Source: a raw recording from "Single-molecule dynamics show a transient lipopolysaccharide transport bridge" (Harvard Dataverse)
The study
The authors label one subunit of the LPS transport machine (LptA, B, C, D or E) in bacteria, inferred to be live Escherichia coli, and film single molecules by TIRF, which lights only the side of each cell next to the coverslip. By general knowledge, these proteins carry LPS from the inner to the outer membrane.

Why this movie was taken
It is one of several recordings of labelled LptB, the cytoplasmic ATPase of the inner-membrane complex, in cells with arabinose-inducible extra wild-type LptC. This is the control without arabinose, to compare with induced cells. Yellow to white is LptB (tag and dye unknown). Blue is cell bodies from one inverted phase-contrast still taken about 57 s earlier and repeated in every frame, so it cannot show change and may be offset. No stimulus. 150 frames, 0.10 s apart, 0 to 15.2 s of a 51 s recording; 30.7 µm crop, 0.080 µm per pixel. Smoothed, static background subtracted, fixed contrast, no bleach or drift correction. Spots may vanish by bleaching, blinking or leaving the lit zone; some may be dye on the glass.

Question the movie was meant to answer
How do LptB spots behave in cells without induced extra LptC?

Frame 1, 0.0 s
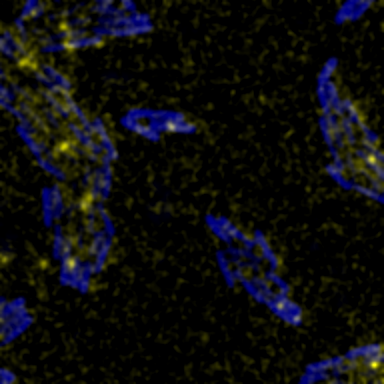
The cells, inferred to be live *E. coli*, carry labelled LptB, the ATPase that powers LPS export. In work elsewhere, two LptB subunits sit on the cytoplasmic face of the inner membrane beneath LptF and LptG. ATP binding and hydrolysis by LptB drive LptFG to lift LPS out of the membrane and pass it to LptC, then along periplasmic LptA to LptD/E in the outer membrane. A complex joined to this bridge should be tethered at both membranes and nearly still, while an unbridged one should drift in the inner membrane, so LptB's motion can report, indirectly, on assembly. This control, without induced extra LptC, provides the baseline for asking whether the amount of LptC changes that behaviour.

At the start, the cells show a few compact LptB spots over a fainter, uneven haze, both in the crowded cluster and in more isolated cells. The compact spots probably mark molecules or small groups that moved little during the exposure; the haze could include faster or out-of-focus LptB, or autofluorescence. A few spots lie outside the cell outlines beside the cluster and may be dye on the glass, or cells misplaced by the earlier still. One frame cannot yet separate tethered from mobile LptB.

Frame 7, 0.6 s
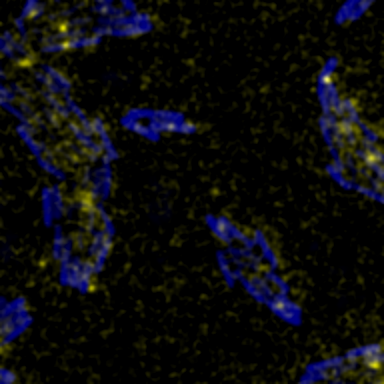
LptB already shows two behaviours within 0.6 s. Several spots hold their place: one in the large cell at the right, one in the cell at the lower right edge, one near the tip of the isolated pair, and a few in the upper part of the cluster, each shifting by no more than about 0.2 µm. A freely diffusing inner-membrane protein would typically wander about half a micrometre in this time, so these molecules are probably held, as expected for LptB in a complex bridged to the outer membrane.

Other signals are brief. The spot in the middle of the cluster breaks up into haze within 0.1–0.2 s, and the one near the cluster's lower end fades by about 0.5 s, while a new spot lights up near the narrow pole of the right-hand cell. Unbridged LptB drifting through the lit zone could do this, but so could bleaching or blinking. A spot outside the cells also stays put, probably dye on glass, so stillness alone does not prove bridging.

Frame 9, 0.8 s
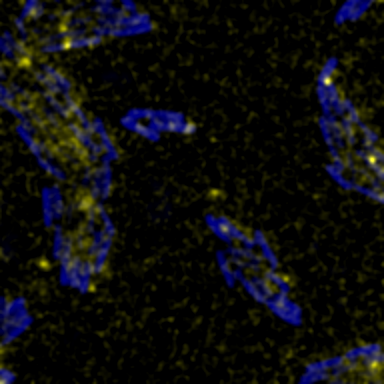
LptB at the narrow pole of the right-hand cell now looks held rather than brief: since lighting up, it has stayed within about 0.2 µm. The spot deeper in the same cell and one along the edge of an upper-cluster cell also persist, as expected if LptB sits in a complex bridged to the outer membrane, although 0.2 s is a short test.

In the isolated pair, the held spot near the tip is steady to 0.7 s and fades sharply at 0.8 s. A second spot about 2 µm away brightens at 0.8 s, but it was already faintly lit while the first was on, so it is a separate molecule rather than the same one relocated. The sudden loss fits bleaching or blinking at least as well as release from a bridge. In the small cell, signal shifts from mid-body toward the tip, about 1.4 µm apart; both sites are lit together at 0.6 s, so this too is two molecules, one dimming as the other brightens.

Beside the cells, two spots persist on the glass, still limiting what stillness alone can prove.

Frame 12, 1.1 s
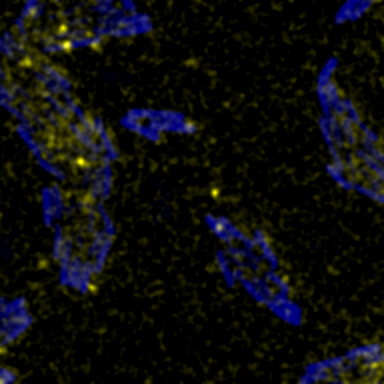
LptB drops out of view at several sites where it had looked held, while others stay put. In the right-hand cell, the spot at the narrow pole and the one deeper inside both vanish between 0.8 and 0.9 s, with no neighbouring spot to suggest they walked away. Bleaching or blinking explains such losses most simply, though release followed by fast diffusion into haze is possible. The polar molecule was therefore followed for only about 0.3 s, which is weak evidence for a bridged complex. Two or three upper-cluster spots, including the one along the cell edge, remain in place and are still the better candidates.

Lower in the cluster, a new LptB spot emerges at 0.9 s and brightens by 1.1 s, shifting about 0.4 µm. That could be constrained drift in the inner membrane, but the faint start makes its position uncertain. Beside the cells, one stationary spot brightens and another dims, so intensity can change here without any motion.

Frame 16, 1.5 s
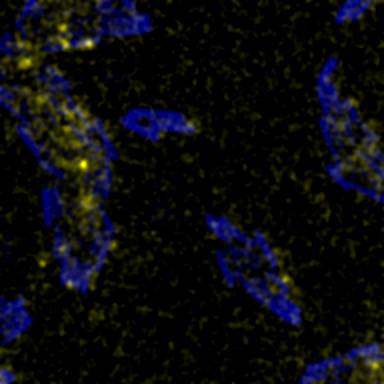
LptB now shows a gradation of motion rather than a clean split between held and mobile. Along the upper-cluster cell edge, one molecule stays within about 0.1 µm for 0.4 s, though it dims at the end, and remains the best candidate for a bridged complex. Its neighbour on the same edge is lost at 1.2 s. If the signal returning at 1.3 s is the same molecule, it then slides about 0.35 µm along the edge toward the steady one, as LptB drifting in the inner membrane could, but two blinking molecules would look alike.

Lower in the cluster, the spot that emerged at 0.9 s stays bright and creeps about 0.3 µm in small steps; slow diffusion or loose tethering both fit. Below it, a broad patch stays blurred, perhaps several molecules or faster LptB.

Beside the isolated pair, an off-cell spot fades in place by 1.3 s, and the pair's tip spot goes too. The off-cell loss supports bleaching or blinking, with no release needed.

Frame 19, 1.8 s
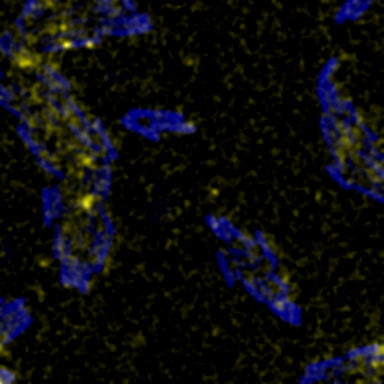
Two LptB signals on the upper-cluster cell edge, about 1.8 µm apart, now stay within roughly 0.1 µm for 0.3 s, strengthening the case that both are held, plausibly in bridged complexes. The one that had dimmed is faint at 1.6 s and bright again at 1.7 s in the same place, so fading here is probably blinking or a change in depth, not release. Its neighbour, which may have slid earlier, is now just as still. An LptB captured after drifting could do that, but so could a separate molecule that was never mobile.

The LptB lower in the cluster behaves differently: it creeps about another 0.4 µm and dims at 1.7 s, fitting slow or loosely tethered motion. Below it, the blurred patch tightens into a bright spot, from slowing or an added molecule. In the lower-right cell, a spot holds its site to 1.7 s, then dims to about half at 1.8 s without moving.

The off-cell spot that faded at 1.3 s lights again at 1.8 s in exactly the same place, so a return in place need not be LptB.

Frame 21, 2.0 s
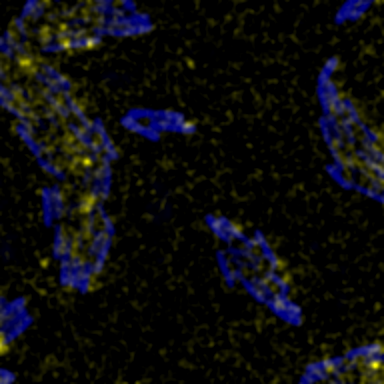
The LptB that had been creeping through the lower cluster now stops, staying within about 0.1 µm for 0.2 s while its spot sharpens. That could be capture into a bridged complex, but slow diffusion can pause this long by chance. Below it, the bright spot does the opposite and loosens back into a dimmer, elongated patch by 2.0 s. Its earlier tightening was therefore not lasting capture; LptB moving again, or several molecules blinking in turn, would explain it.

The two LptB signals on the upper-cluster cell edge have now held for about 0.5 s, and a third, deeper in that cell, also stays put. All three remain good candidates for bridged complexes, although two dim in place by 2.0 s.

In the lower-right cell, the dimmed LptB spot is bright again by 1.9 s at its original site, so it was never released; it has kept that place since the start. One in the isolated pair brightens at 1.9 s and fades at 2.0 s at the site near the tip that was lit in the first 0.7 s, fitting blinking or repeated occupancy. The off-cell spot that returned at 1.8 s is already gone.

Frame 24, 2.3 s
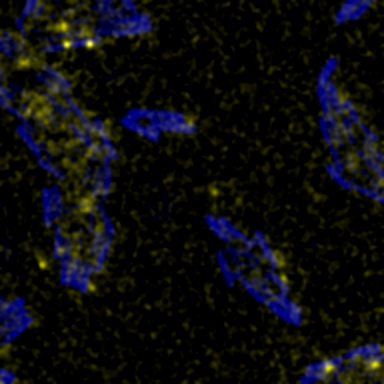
The longest-held LptB signals now look more convincingly tethered. The two on the upper-cluster cell edge sharpen after their brief dimming and still sit within about 0.1 µm, roughly 0.8 s after both were first held. LptB drifting freely in the inner membrane would probably have wandered about half a micrometre, so bridged complexes remain the better reading, though non-specific trapping is possible. The third, deeper in that cell, smears at 2.2 s but is back in the same place by 2.3 s.

The lower-cluster LptB that had stopped does not stay: it dims and elongates at 2.1 s, then is lost in haze by 2.2 s. Its pause was therefore not shown to be lasting capture. Renewed motion could spread the signal this way, but bleaching over a bright haze could look similar.

In the lower-right cell, one LptB has now kept its site for 2.3 s, apart from a dimming at 1.8 s, as firm a hold as those in the upper cluster. A second, nearly 4 µm away, flickers in place, favouring blinking or depth changes over travel between the sites.

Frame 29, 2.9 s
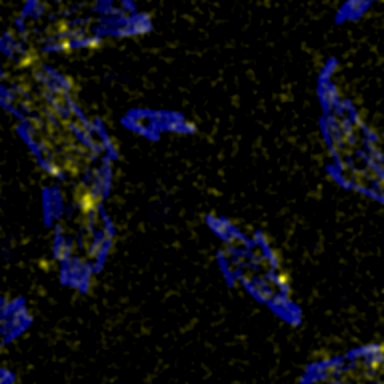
LptB on the upper-cluster cell edge now behaves in two ways. The longer-held molecule stays within about 0.1 µm, and has kept that site since the start, so it has been still for almost 3 s, further support for a bridged complex. Its neighbour holds until 2.6 s, then sits about 0.3 µm farther along the edge from 2.7 s and stays there. A tethered complex could slip and be caught again, but one molecule going dark as another lights nearby would look the same.

In the isolated pair, the LptB lit on the cell edge since 0.7 s sharpens and brightens. It now sits about 0.3 µm from its first position and barely moves for 0.5 s, as a loosely held complex, or a slow one pausing, would.

The lower-cluster signal condenses at 2.4 s, peaks near 2.7–2.8 s and broadens by 2.9 s, shifting up to about 0.4 µm. Several LptB molecules, or slow local motion, fit better than one firm tether.

In the lower-right cell, one LptB spot fades by 2.6 s while the other persists, flickering. An off-cell spot flickers too, so such losses need not mean release.

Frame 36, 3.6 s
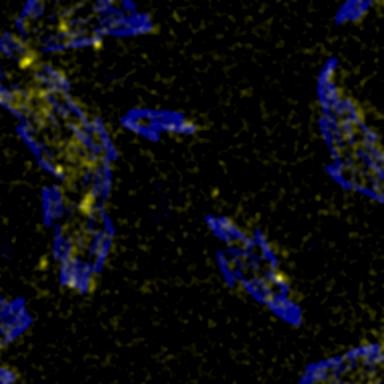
LptB confirms its mix of firmly held and loosely held signals. On the upper-cluster cell edge, one molecule stays within about 0.1 µm through 3.5 s, the whole recording so far, then drops out of view at 3.6 s. So long a hold supports a bridged complex, and the abrupt loss fits bleaching or blinking better than release. Its neighbour nearer the cell's free pole shifts another 0.3 µm or so by 3.1 s, then holds for about 0.5 s. The third, deeper in the cell, also holds, unbroken since the start.

Lower in the cluster, LptB on a cell edge brightens while creeping about 0.4 µm, like a loose tether. The bright signal below it alternates between compact and elongated without leaving its spot, probably several confined molecules blinking.

The isolated pair's LptB dims and re-brightens within about 0.4 µm of its site. In the right-hand cell, LptB appears at the narrow pole at 3.0 s and holds within 0.1 µm. The lower-right cell's remaining spot vanishes at 3.1 s after a 3 s hold, while the off-cell spot beside the pair stays at the site where it has flickered since 0.7 s, again showing that stillness alone cannot identify bridged LptB.

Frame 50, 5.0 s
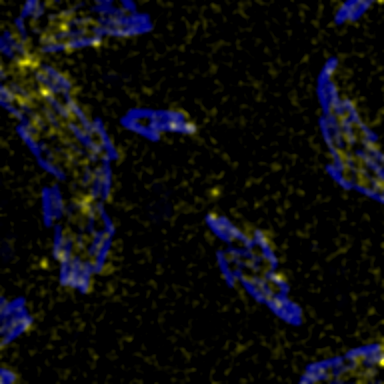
LptB in the upper cluster becomes firmly held in two brightness steps. A faint signal between two cells appears by 3.7 s and stays mostly within 0.2 µm, apart from one 0.25 µm excursion at 4.3 s. It then more than doubles at 4.4–4.5 s in nearly the same place and stays within about 0.1 µm to 5.0 s. A second LptB joining or lighting at a site already held would do this; capture after drift is less well supported.

On the upper-cluster cell edge, the longest-held LptB was missing only at 3.6–3.7 s. It returns in place by 3.8 s at about half its former brightness. Each transporter contains two LptB subunits (PMC8633020), so one labelled subunit bleaching could halve a complex's signal, as could loss of one of two close complexes. Its neighbour fades by 3.8 s and is weak until 4.7–4.8 s, when signal returns nearby. An off-cell spot also vanishes and returns in place, so this pattern needs no LPS-transport biology.

In the isolated pair, the edge LptB persists while a second, about 2 µm away, holds from 3.7 to 4.5 s and then dims; both are bridging candidates. The right-hand cell's polar LptB holds to 5.0 s. The creeping lower-cluster LptB is gone by 3.8 s, so its loose tether cannot be tested further.

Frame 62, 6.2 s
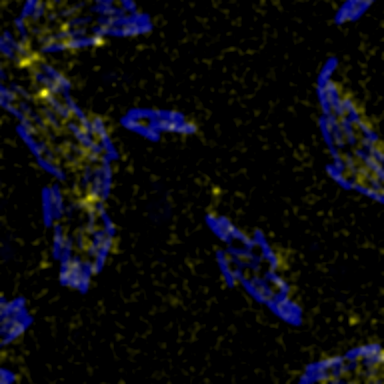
LptB in the upper cluster that stepped up in brightness at 4.5 s now passes a longer test: it stays within about 0.1 µm to 6.2 s, about 2.5 s since it first appeared. That supports lasting attachment, probably in a bridged complex.

On the upper-cluster cell edge, the LptB nearer the pole is lost at 5.4 s, then returns within about 0.4 µm by 5.6 s. The long-held site farther along the edge stays lit at its reduced brightness, and a brighter, blurred signal flares just beside it at 5.2–5.4 s. The half-bright LptB therefore never left for good, which argues against its earlier loss being release, and the flare is probably another LptB passing or lighting nearby.

Other holds are shorter. An LptB in the lower part of that cell group lights up at 5.5 s and fades by 6.1 s with little movement. The isolated pair's edge LptB stays bright to 6.0 s, then dims sharply by 6.2 s. In the right-hand cell, the polar LptB is lost after 5.2 s, a hold of just over 2 s with no drift before the end. The lower-cluster patch tightens, blurs and re-forms up to 0.5 µm away, again like several LptB molecules or confined motion.

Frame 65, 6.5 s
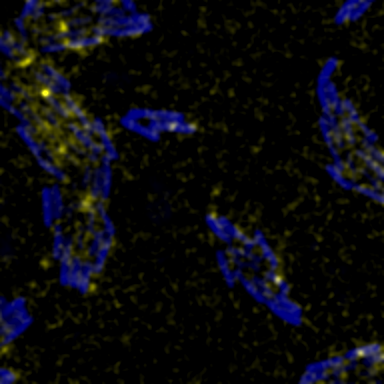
LptB held most firmly in the upper cluster stays compact and within about 0.1 µm throughout, as expected of a bridged complex, although 0.3 s adds little. The signal about 2.8 µm away, where two cells meet, is less stable: it is tight at 6.3 s, elongated by 6.4 s and a curved streak by 6.5 s. LptB loosening into local motion along the membrane could do this, but so could several molecules blinking in turn.

On the upper-cluster cell edge, LptB near the pole brightens at 6.4 s about 0.4 µm farther toward the pole, then fades at 6.5 s. A stretched signal farther along that edge, beside the long-held site, also appears at 6.4 s and thins into a streak, probably a moving LptB or a few close molecules. The one deeper in that cell blurs at 6.3 s and returns in place.

In the isolated pair, the edge LptB that had dimmed at 6.2 s brightens again at 6.4–6.5 s at the same site, so the dimming was blinking or a depth change, not departure. The lower-cluster patch loosens again. An off-cell spot drops out at 6.4 s, so bleaching or blinking still competes with release.

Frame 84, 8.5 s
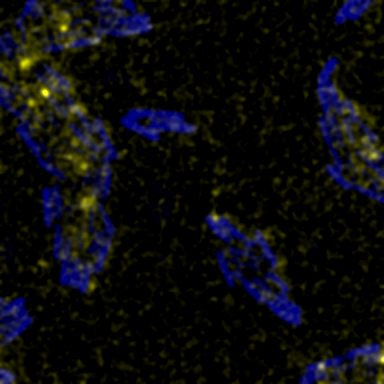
The firmly held LptB in the upper cluster passes its hardest test: it is within about 0.1 µm of its site to 8.5 s, roughly 4 s since it sharpened. Free LptB should wander well over a micrometre in that time, so stable attachment is likely, plausibly in a bridged complex. The junction signal near it keeps stretching and tightening without leaving, fitting confinement or several molecules.

Lower in that group, LptB appears by 7.1 s, is sharpest at 7.5 s, then dims and shifts about 0.7 µm by 8.2 s. Release into slow membrane drift would look like this, but a second molecule nearby could too.

The isolated pair's edge LptB is gone by 6.8 s, ending about 6 s of nearly continuous signal that crept some 0.6 µm early and then stayed confined. At the pair's other end, LptB at the tip sharpens by 6.9 s and holds within about 0.1 µm to 8.5 s, so isolated cells keep firmly held LptB too. In the small cell, LptB recurs at one mid-body site, as it has since about 3 s. The right-hand cell gains an LptB spot by 8.1 s, still too brief to classify.

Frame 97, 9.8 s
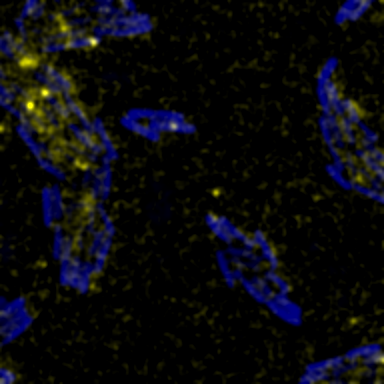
LptB at the firmly held upper-cluster site remains within about 0.1 µm, extending the hold to about 6 s since it first appeared. This strengthens the case for stable attachment, probably in a bridged complex. About 1.5 µm away, LptB flashes compactly at 8.6 s, is missing by 8.9 s, and is compact again from 9.1 s, staying within about 0.3 µm to 9.8 s. A held molecule that blinks fits this better than fresh capture, though a replacement is possible.

Lower in that group, a sharp LptB spot appears by 8.7 s, about 1 µm from the 8.5 s signal, dims, re-brightens at 9.4 s and is lost in haze by 9.6 s. At 9.4–9.5 s both sites are lit in turn, so at least two molecules fit better than one moving back and forth.

LptB in the small cell continues at its long-used site, and the isolated pair's tip LptB keeps its place, now for almost 3 s. LptB on the upper-cluster edge near the free pole is bright again from 9.1 s, about half a micrometre from its last position. The right-hand cell's candidate dims at 8.9 s but recovers in place and lasts to about 9.4 s. An off-cell spot blinks in place, so recurrence alone cannot show bridging.

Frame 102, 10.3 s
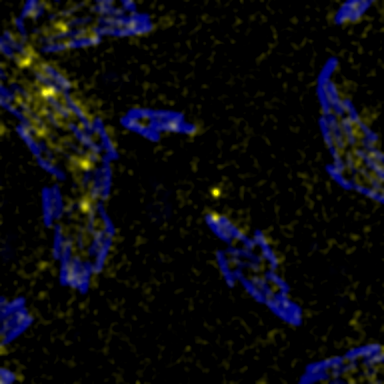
LptB in the upper cluster loses one of its two neighbouring held signals, about 1.5 µm apart. One dims at 9.9 s, shifts by no more than about 0.2 µm and is gone at 10.0 s. Loss almost in place fits bleaching or blinking, though release from a bridged complex into fast diffusion is possible. The other stays within about 0.1 µm to 10.2 s, then lengthens into a close doublet at 10.3 s. A second LptB lighting beside it, or a small slip of a tethered complex, would look like this.

Lower in the cluster, LptB alternates between patch and spot at two sites, both compact at 10.3 s. The synchrony is probably chance, and neither shows lasting capture.

LptB at the isolated pair's tip dims at 10.0 s and brightens again in place, fitting blinking of a held molecule; it has now kept that site for more than 3 s. The off-cell spot about 2 µm away also fades and re-brightens in place, so recurrence still cannot identify bridging.

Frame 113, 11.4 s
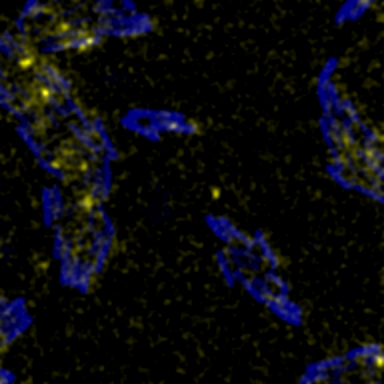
LptB at the firmly held upper-cluster site is compact again at 10.6 s, lengthens once more at 10.7–11.0 s as signal appears about 0.25 µm to one side, and is a single spot by 11.1 s at its original place. A second LptB lighting nearby fits this repeated doublet better than lasting slippage. The main hold now spans almost 8 s, strongly favouring stable attachment, probably in a bridged complex.

About 1.7 µm away, LptB sharpens at 10.7 s, shifts perhaps 0.3 µm as it dims, and is lost by 11.0 s. It lies near the neighbour that vanished at 10.0 s, so blinking or a newly arriving LptB could explain it.

Lower in the cluster, LptB dims after 10.5 s and sharpens again at 11.2 s within 0.2 µm of the same place. This weakens my earlier doubt about lasting capture there, though another molecule may have lit up. The patch below stays broad.

LptB at the isolated pair's tip ends a hold of about 4.4 s: it shifts slightly by 11.3 s and drops out at 11.4 s. Blinking or the start of release would both look like this. In the right-hand cell, LptB lights from 10.7 s and stays within about 0.1 µm. The lower-right cell's LptB and the off-cell spot return in place, so recurrence still does not identify bridging.

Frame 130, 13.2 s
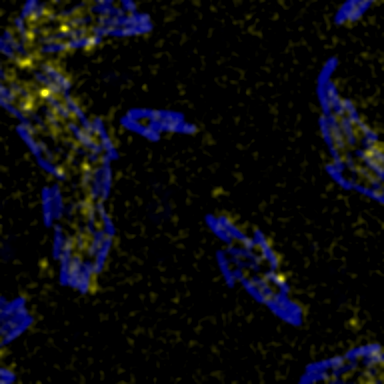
LptB at the isolated pair's tip gives the clearest hint of release so far. After its drop-out it is lit again at 11.6 s, 0.2–0.3 µm from its held site, then fades as it slides about 0.7 µm farther along the cell by 12.2 s. A complex losing its bridge and drifting in the inner membrane would do this; a second molecule lighting nearby cannot be excluded.

LptB at the firmly held upper-cluster site stays within about 0.1 µm to 13.2 s, extending the hold to about 9.5 s. About 1.7 µm away, a compact signal at 11.7–11.9 s vanishes; 0.7 µm off, LptB lights up by 12.2 s, is sharp by 12.3 s and holds to 13.2 s, dimming slightly. Capture after drift is possible, but earlier flashes at this site fit blinking or repeated occupancy as well. A new LptB spot also appears by 13.0–13.1 s in the next cell, about 2 µm from the junction signal, and sharpens in place.

Lower in the cluster, LptB along the left cell edge shifts about 0.6 µm over 1.8 s, dimming around 12.2 s. Slow or loosely tethered motion fits, as would successive molecules. The right-hand cell's LptB holds its site for about 2.4 s, to near the end. LptB in the lower-right cell is lost by 12.5 s, while one is lit on the isolated pair's edge from 12.9 s, too briefly to classify.

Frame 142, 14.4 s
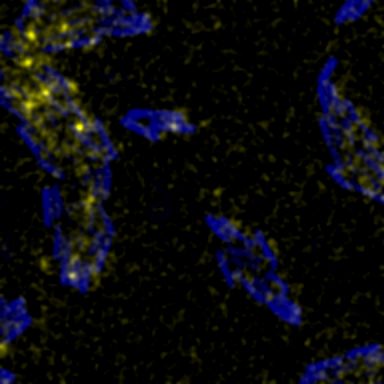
LptB at the firmly held upper-cluster site stays within about 0.1 µm to 14.4 s, extending the hold to almost 11 s, still most simply a bridged complex. It dims at the end without moving, which alone does not indicate release. The neighbour about 1.7 µm away dims slightly at 13.2 s, but otherwise stays bright at one site until it dims in place at 14.4 s, so it has now been held for more than 2 s, which favours a tethered LptB over a chance visitor. The LptB that appeared in the next cell at 13.0–13.1 s is as still, within about 0.1 µm, adding a third bridging candidate.

Lower in that cell group, LptB appears at about 13.8–14.0 s and sharpens by 14.2 s, shifting roughly 0.2–0.4 µm as it does so. Capture would look like this, but so would a held molecule brightening. At the cluster's lower tip, LptB also lights up from 13.7 s and stays put. Near the free pole of the upper-cluster edge, LptB brightens by 13.6 s, stretches at 14.2 s and is nearly gone by 14.4 s; local movement or two molecules both fit.

The isolated pair's edge LptB fades by 13.6 s, so it gives no evidence of lasting attachment.

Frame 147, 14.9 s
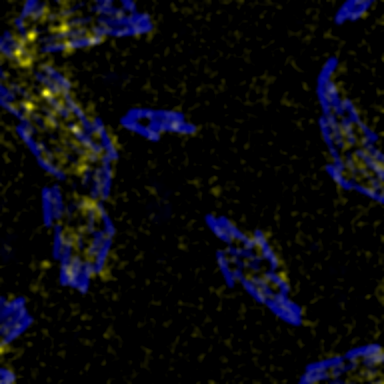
LptB at the firmly held upper-cluster site and at its neighbour about 1.7 µm away both regain compact signal and stay within about 0.1 µm to 14.9 s. The dimming at 14.4 s was therefore not lasting loss at either site; this hold now exceeds 11 s, most simply a bridged complex. It is not the longest: dimmer LptB deep in the upper-cluster cell has kept one place since 0.0 s.

Lower in that group, the LptB that sharpened by 14.4 s holds to 14.7 s, then dims and shifts about 0.3 µm by 14.9 s. Loosening into slow membrane drift would look like this, though the faint signal makes its position uncertain. Where the two cells meet, a second LptB signal lights at 14.6 s roughly 1.2 µm from the junction signal and persists beside it, favouring several molecules over one stretching complex.

In the lower-right cell, LptB flashes only at 14.6 s. So without induced LptC, LptB includes long-held, loosely confined and transient signals, but blinking prevents reading losses as release.

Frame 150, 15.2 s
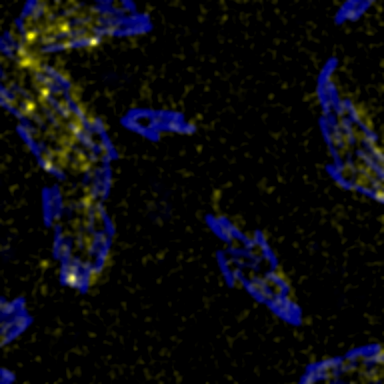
LptB at the firmly held upper-cluster site and at its neighbour about 1.7 µm away stays within about 0.1 µm to 15.2 s. The firm hold is now about 11.5 s, most simply a bridged complex, and LptB deep in the upper-cluster cell has held for the full 15.2 s. Off-cell dye holds as long, so stillness remains suggestive only. Where the cells meet, one of the two LptB signals fades while the other holds, consistent with separate molecules.

At the cluster's lower tip, LptB lit since 13.7 s dims briefly at 14.9 s, then brightens from 15.0 s into a sharp spot. A held molecule blinking or moving deeper into the lit zone fits this better than a mobile one newly slowing there. LptB near the free pole of the upper-cluster edge brightens, dims and returns nearby, while the isolated pair's edge LptB peaks at 15.0–15.1 s and is gone by 15.2 s, too brief to classify.

So without induced LptC, some LptB is stably attached while other signals are loosely confined or short-lived. Only the induced cells can show whether LptC changes that balance.

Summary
LptB is the cytoplasmic ATPase whose activity, by general knowledge, drives LptFG to pass LPS onto the LptC–LptA–LptD/E bridge. Joined to the bridge, LptB should be nearly still; unbridged, it should drift in the inner membrane. This control shows both kinds of behaviour. Some LptB was held: deep in the upper-cluster cell one signal kept its place for all 15.2 s, and another on that cell's edge did so too, apart from a gap at 3.6–3.7 s, after which it was half as bright. The brightest hold appeared at 3.7 s, stepped up at 4.5 s and lasted about 11.5 s. Isolated cells also held LptB, at the pair's tip for about 4.4 s and in the small cell from about 3 s, with blinks. Other LptB crept several tenths of a micrometre, along the upper-cluster edge, on the pair's edge from 0.7 to 6.7 s, and in the lower cluster. Held signals spread no farther over 2 s than over 0.1 s, whereas creeping ones spread as if diffusing at roughly 0.02–0.09 µm²/s. A model inner-membrane protein elsewhere diffuses at about 0.4 µm²/s (PMC4276291), so faster LptB may lie in the haze. Attachment, probably to bridged complexes, explains the longest holds.

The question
Partly answered. Without induced LptC, LptB shows long-held, slowly moving and short-lived signals. The 5.0, 10.3 and 15.2 s frames show the firmest hold; the pair's tip between 10.3 and 13.2 s shows a hold followed by drift, the best candidate for release. Dwell times and fractions remain uncertain: bleaching and blinking can mimic release, and a returning signal may be a replacement molecule. Two off-cell spots also blink at fixed sites for most or all of the recording and are as still as the held LptB, so stillness alone does not prove bridging. Signals held for at least 2 s, off-cell spots included, numbered 16 here, 16 and 10 in two other uninduced recordings, and 9 and 12 in two induced ones. Cell area and labelling differ, so this simple count shows no clear effect of LptC and cannot exclude one.

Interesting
1. The long-held LptB on the upper-cluster edge drops to about half brightness after 3.6 s without moving, and the firmest site more than doubles at 4.4–4.5 s. Each complex carries two LptB subunits, so single dyes switching off or on within one complex could explain this, as could neighbouring complexes. Confidence is moderate for the steps and low for the cause. Unsaturated step counting in fixed cells would test it.

2. LptB near the free pole of the upper-cluster edge wanders over about 1.2 µm in 15 s, pausing for a second or so at a time, and the pair's tip LptB slides almost 0.9 µm after its long hold. Bridges might break and re-form, or several molecules might take turns. Confidence is low. Sparser labelling with tracking, with and without LptA depletion, would separate these.

3. Compact signals are as plentiful at the end as at the start, about 13 per frame in the whole field, although mean brightness falls by about a fifth. Dye recovery or new LptB arriving could balance bleaching. Confidence is moderate for the count, low for the cause. Counting at different laser powers, and bleaching a patch to watch recovery, would test it.

